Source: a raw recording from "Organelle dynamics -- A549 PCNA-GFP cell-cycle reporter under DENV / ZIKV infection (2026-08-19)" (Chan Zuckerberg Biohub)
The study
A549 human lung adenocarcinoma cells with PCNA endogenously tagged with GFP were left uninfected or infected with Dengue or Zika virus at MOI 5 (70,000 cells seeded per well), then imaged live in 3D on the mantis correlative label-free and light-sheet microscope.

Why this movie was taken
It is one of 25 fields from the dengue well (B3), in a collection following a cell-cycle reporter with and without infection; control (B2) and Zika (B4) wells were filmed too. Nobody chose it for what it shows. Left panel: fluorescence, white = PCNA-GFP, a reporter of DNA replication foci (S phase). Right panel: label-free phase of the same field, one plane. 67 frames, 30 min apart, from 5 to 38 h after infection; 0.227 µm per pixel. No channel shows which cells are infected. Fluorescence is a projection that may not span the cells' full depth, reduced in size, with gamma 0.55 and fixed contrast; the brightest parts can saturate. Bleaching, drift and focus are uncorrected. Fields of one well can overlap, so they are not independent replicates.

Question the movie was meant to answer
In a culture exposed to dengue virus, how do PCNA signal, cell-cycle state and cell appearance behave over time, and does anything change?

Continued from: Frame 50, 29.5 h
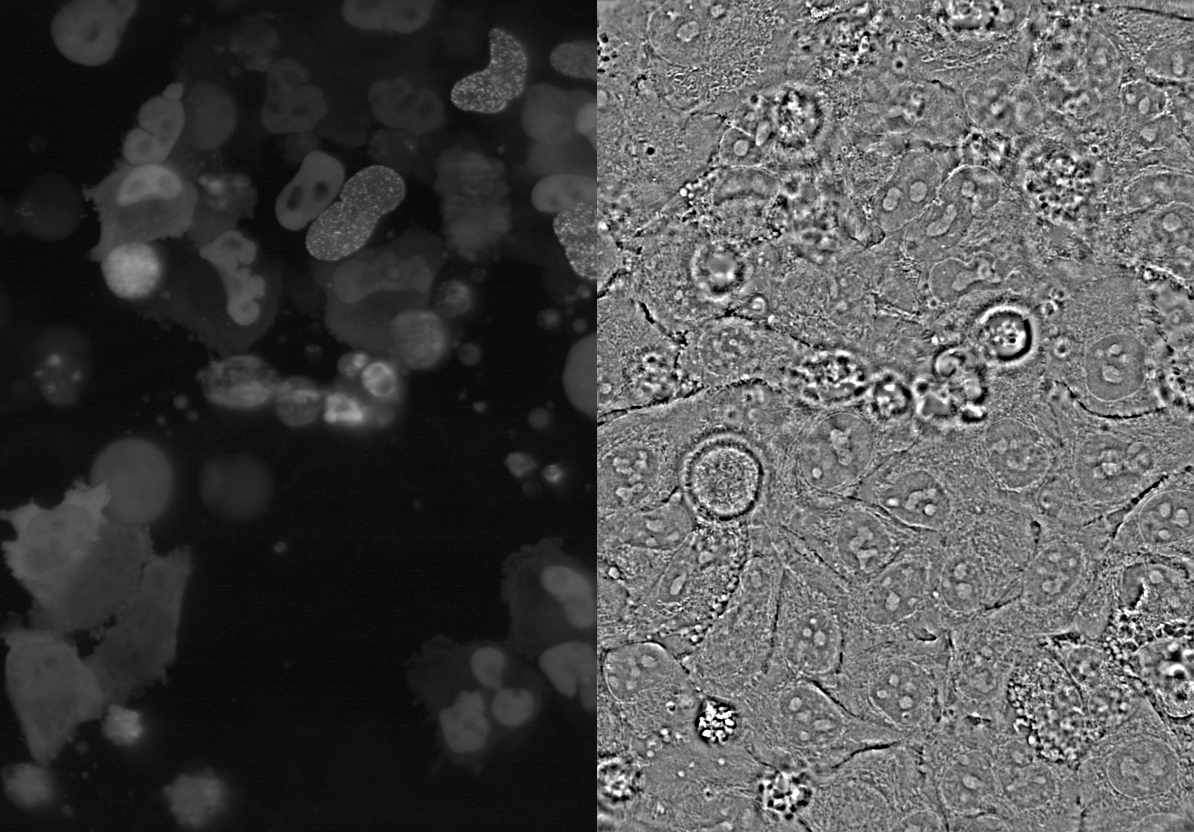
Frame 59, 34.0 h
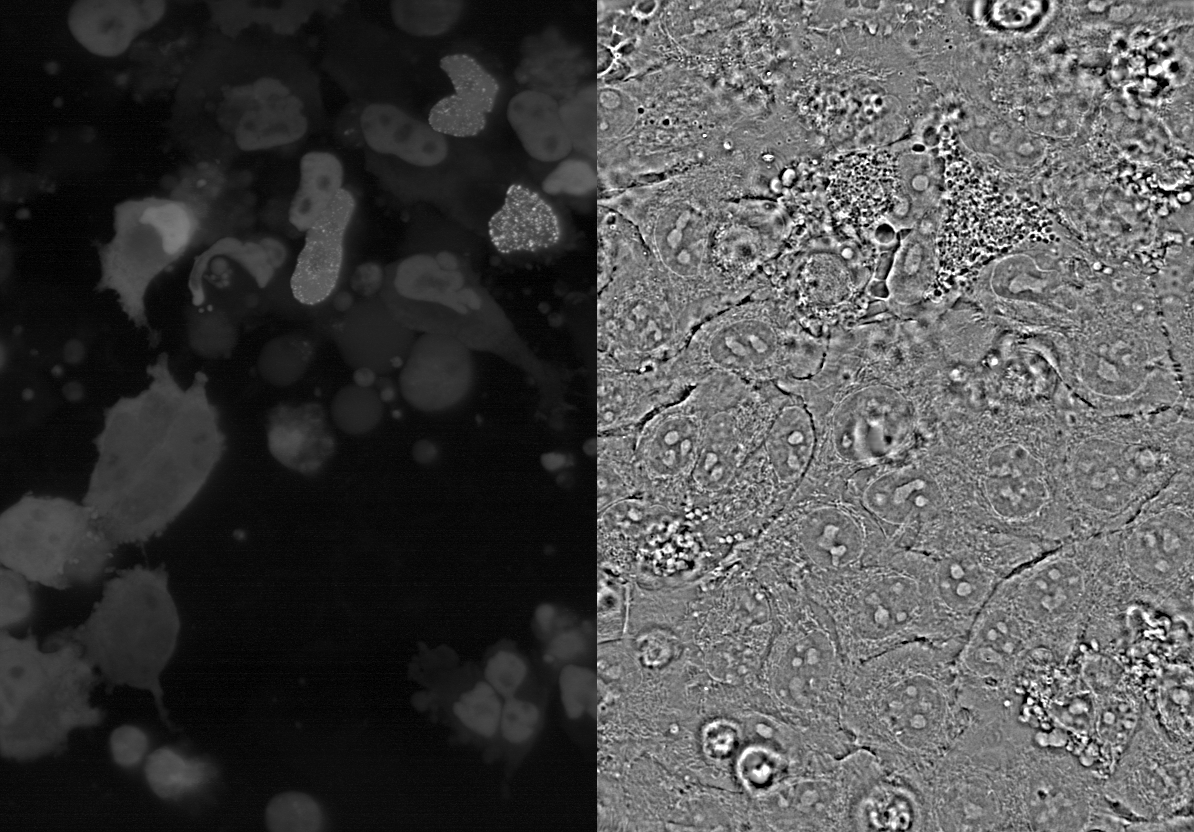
Late in the movie the stress becomes cytoplasmic as well as nuclear: cells near the centre fill with vacuoles from about 31 h, and by 34.0 h two dense vacuolated patches flank the central nuclei. Swollen ER or endosomes are likely sources. Flaviviruses can remodel the ER, but no marker links these vacuoles to dengue. The lobed nucleus beside them is still intact and bends into a crescent around a round, speckled body, so its shape may now reflect pressing by a large vacuole or an engulfed corpse. The upper-left bilobed nucleus is lost between 33.5 and 34.0 h, probably to death.

Replication has become irregular. The right-edge nucleus has clear foci at 30.5 h, shows almost diffuse PCNA from 31.0 to 33.0 h, then bright, coarse foci by 34.0 h, with no mitosis between. Clamps may have unloaded and reloaded, as in stalled replication, re-replication or repair, although a focus shift could exaggerate the gap. The kidney-shaped nucleus keeps foci that grow fainter. The dumbbell-shaped one still has fine foci after nearly 20 h.

The delayed-G2 cell leaves mitosis by 30.0 h and respreads by 31.0 h, probably as two adjoining daughters. Label-free shows re-formed nuclei with nucleoli by 33 h, yet PCNA is not concentrated in them at 34.0 h. The bright beaded body swells into a smooth sphere by 30.0 h, suggesting late membrane failure.

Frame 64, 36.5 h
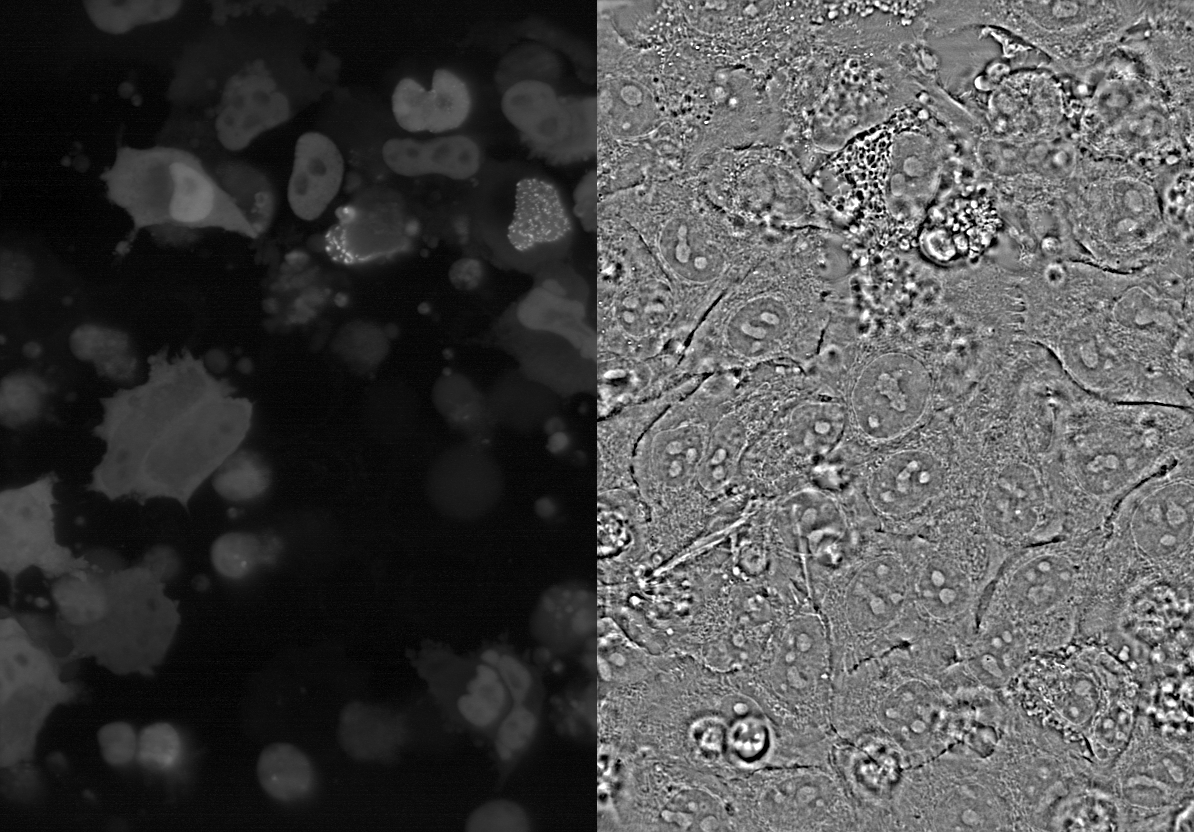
Death now takes a cell in the middle of an unusually long S phase. The dumbbell-shaped nucleus still has faint PCNA foci at 35.0 h, about 20.5 h after it entered S and without ever forming late-stage clumps. It contracts by 35.5 h into a bright compact body, then breaks into beads by 36.5 h beside PCNA that has spread into the cell. The bright foci then are probably trapped in condensing chromatin, not new replication. The lower-left nuclei completed S in about 12–14 h, and two uninfected nuclei filmed alongside took about 14 and 15.5 h, so this cell's replication was probably slowed or stalled before it died. The vacuolated patch to its right collapses into a blebbing mass, so it was probably this cell's cytoplasm and vacuolation preceded apoptosis. The smooth nucleus overlapping its upper end is intact beside the remaining vacuolated patch.

The crescent nucleus beads at its edge, shrinks by 35.5 h and fragments by 36.0 h. The kidney-shaped nucleus loses its last foci by 36.5 h, but its foci faded without first gathering into the large clumps seen at earlier S exits, so it may be entering G2 or unloading clamps before replication is complete. The right-edge nucleus stays in coarse-focus S. The delayed-G2 cell's likely daughters still lack concentrated nuclear PCNA. Whether dengue drives these deaths remains unproven.

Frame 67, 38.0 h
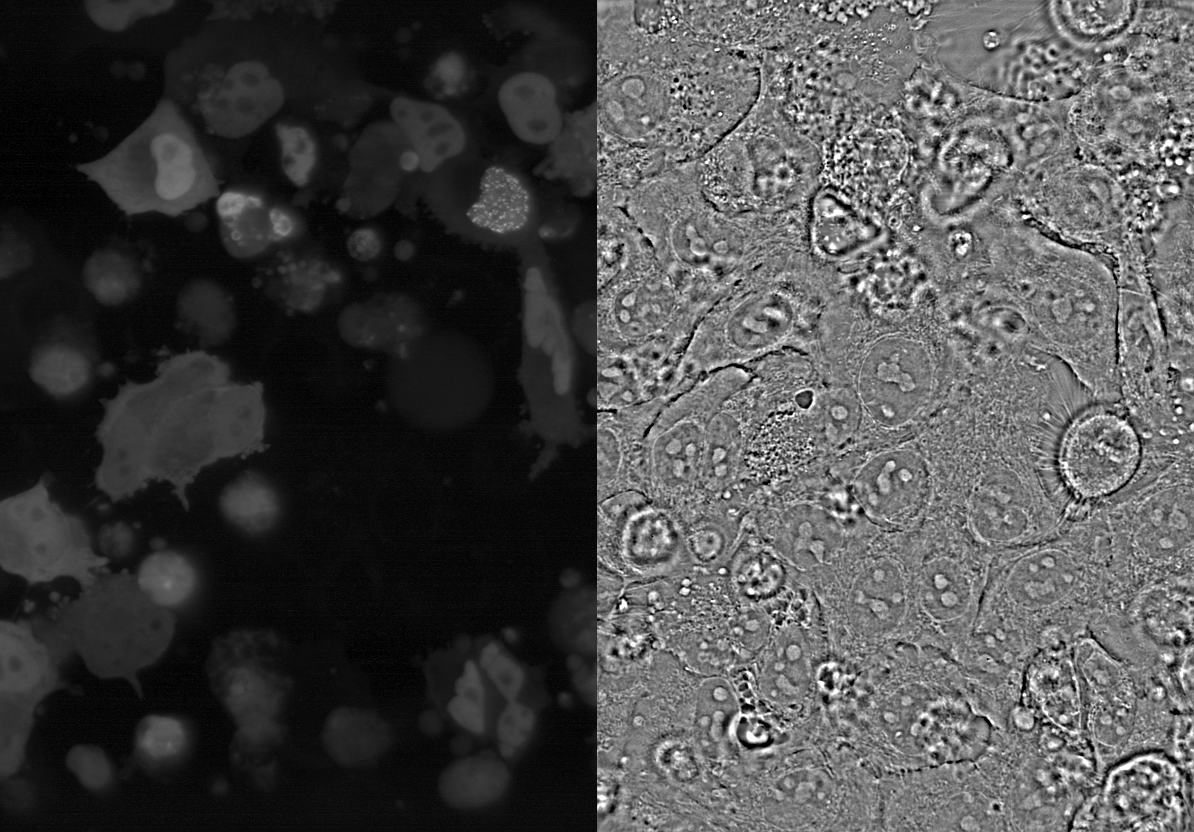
The culture ends with death still spreading, while other cells probably enter mitosis. The kidney-shaped nucleus, which had just lost its last foci, collapses by 37.0 h into a small PCNA-bright body beside blebbing granules; PCNA does not fill a rounded cell, so apoptosis fits better than mitosis, and that loss of foci may have been an early step in dying rather than entry into G2. The smooth nucleus by the remaining vacuolated patch indents at 37.5 h and is shrunken by 38.0 h as the vacuoles give way to granules, again suggesting that vacuolation precedes death. The dim sphere near the centre swells by 37.5 h, probably a corpse taking up water above the layer.

Three cells without detectable PCNA are round by 38.0 h, one with retraction fibres, so mitotic entry probably continues. The right-edge nucleus keeps its S-phase foci, and the delayed-G2 cell's likely daughters still lack concentrated nuclear PCNA 8 h after mitosis. Over 33 h, cycling never stops while deaths accumulate. Uninfected fields filmed in parallel still hold several S-phase nuclei and few corpses at 38 h, so the decline is not simply an effect of time or imaging. Attributing it to dengue still needs an infection marker and controls matched for density.

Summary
These A549 cells load PCNA onto replicating DNA, so its clustering follows each S phase, and its spread through a rounded cell marks envelope breakdown at mitosis. In most tracked cells, foci coarsen over hours, then disappear within about an hour as clamps unload (central nuclei, 8–10.5 h; lower-left group, 21–22 h). S lasted about 12–14 h in the lower-left cells, but one nucleus kept foci from 14.5 h until it died after 35 h. G2 often lasted about 2 h, but some took 3.5 or about 7 h.

The early culture cycled out of step. From 10.5 to 17.5 h, several mitoses ended with uneven nuclei, multinucleation or apparently anucleate cytoplasm, while others, such as the central division at 21 h, looked normal. Clear deaths began around 13 h and accumulated from about 19 h, taking cells in S phase, in probable G2 and after failed division. Vacuolation from about 31 h preceded some deaths. Visible S-phase nuclei fell from about ten at 5 h to five at 19.5 h, three at 27.5 h and one at 38 h, although PCNA-negative cells still rounded as if entering mitosis.

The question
The movie answers this partly. It shows change clearly: focus-rich nuclei at 5 and 10.5 h give way to mostly diffuse or cytoplasmic PCNA, with beaded and granular dying cells at 27.5 and 38 h. S-phase exit (17.5–22 h) and mitosis (10.5, 21, 29 h) show that no uniform block operates.

Comparison fields sharpen this. Three uninfected fields keep dividing, still show S-phase nuclei at 38 h and have few corpses, whereas a second dengue field also fills with dying cells. Granular, dying-looking label-free area rises from about 1 to 15% here and is only 1–2% in the uninfected fields at 38 h. Total PCNA signal falls by nearly half here but not in those fields, so bleaching alone is an unlikely cause. The deaths are therefore associated with the dengue well. Proof is still missing: there is one well per condition, the uninfected fields began much sparser, and no marker identifies infected cells. Abnormal mitosis is less specific, since an uninfected division also left a multilobed nucleus.

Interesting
1. One nucleus stayed in S for at least 20.5 h, with fine foci and no late clumps, then died; two uninfected nuclei took about 14 and 15.5 h. Another lost most of its foci at 31–33 h and regained them by 34 h without mitosis. Slowed or stalled replication would explain both. The first is well tracked, the second could be exaggerated by focus. Test with an EdU pulse, γH2AX and viral-antigen staining, against density-matched controls.

2. Some cells fail to concentrate PCNA in re-formed nuclei for hours after mitosis; the probable daughters at 38 h have waited 8 h. Uninfected daughters also kept much PCNA in the cytoplasm, but their nuclei stood out within about 3 h. In infected Huh-7 cells, nucleoporins fall by 24 h through the viral protease (PMC7354628), so impaired import is plausible, though slow cases here began early. Test with an NLS reporter, lamin and nucleoporin staining.

3. A large, apparently anucleate cytoplast lived from about 13 h until it blebbed at 26 h, and its multinucleate neighbour died at 23.5 h. Failed chromosome partition may produce delayed death, but an uninfected cell with a multilobed nucleus lived at least 25 h after its mitosis, so failed division need not be lethal. Test with a DNA dye, tubulin and caspase-3/7 reporters in both conditions.

4. Many PCNA-negative cells keep intact nuclei at 38 h, while tracked deaths are mainly in PCNA-positive cells. Tracking favours fluorescent cells, so confidence is low; light alone is unlikely, because fluorescent uninfected cells survive. Test by counting label-free deaths in both classes with infection staining.

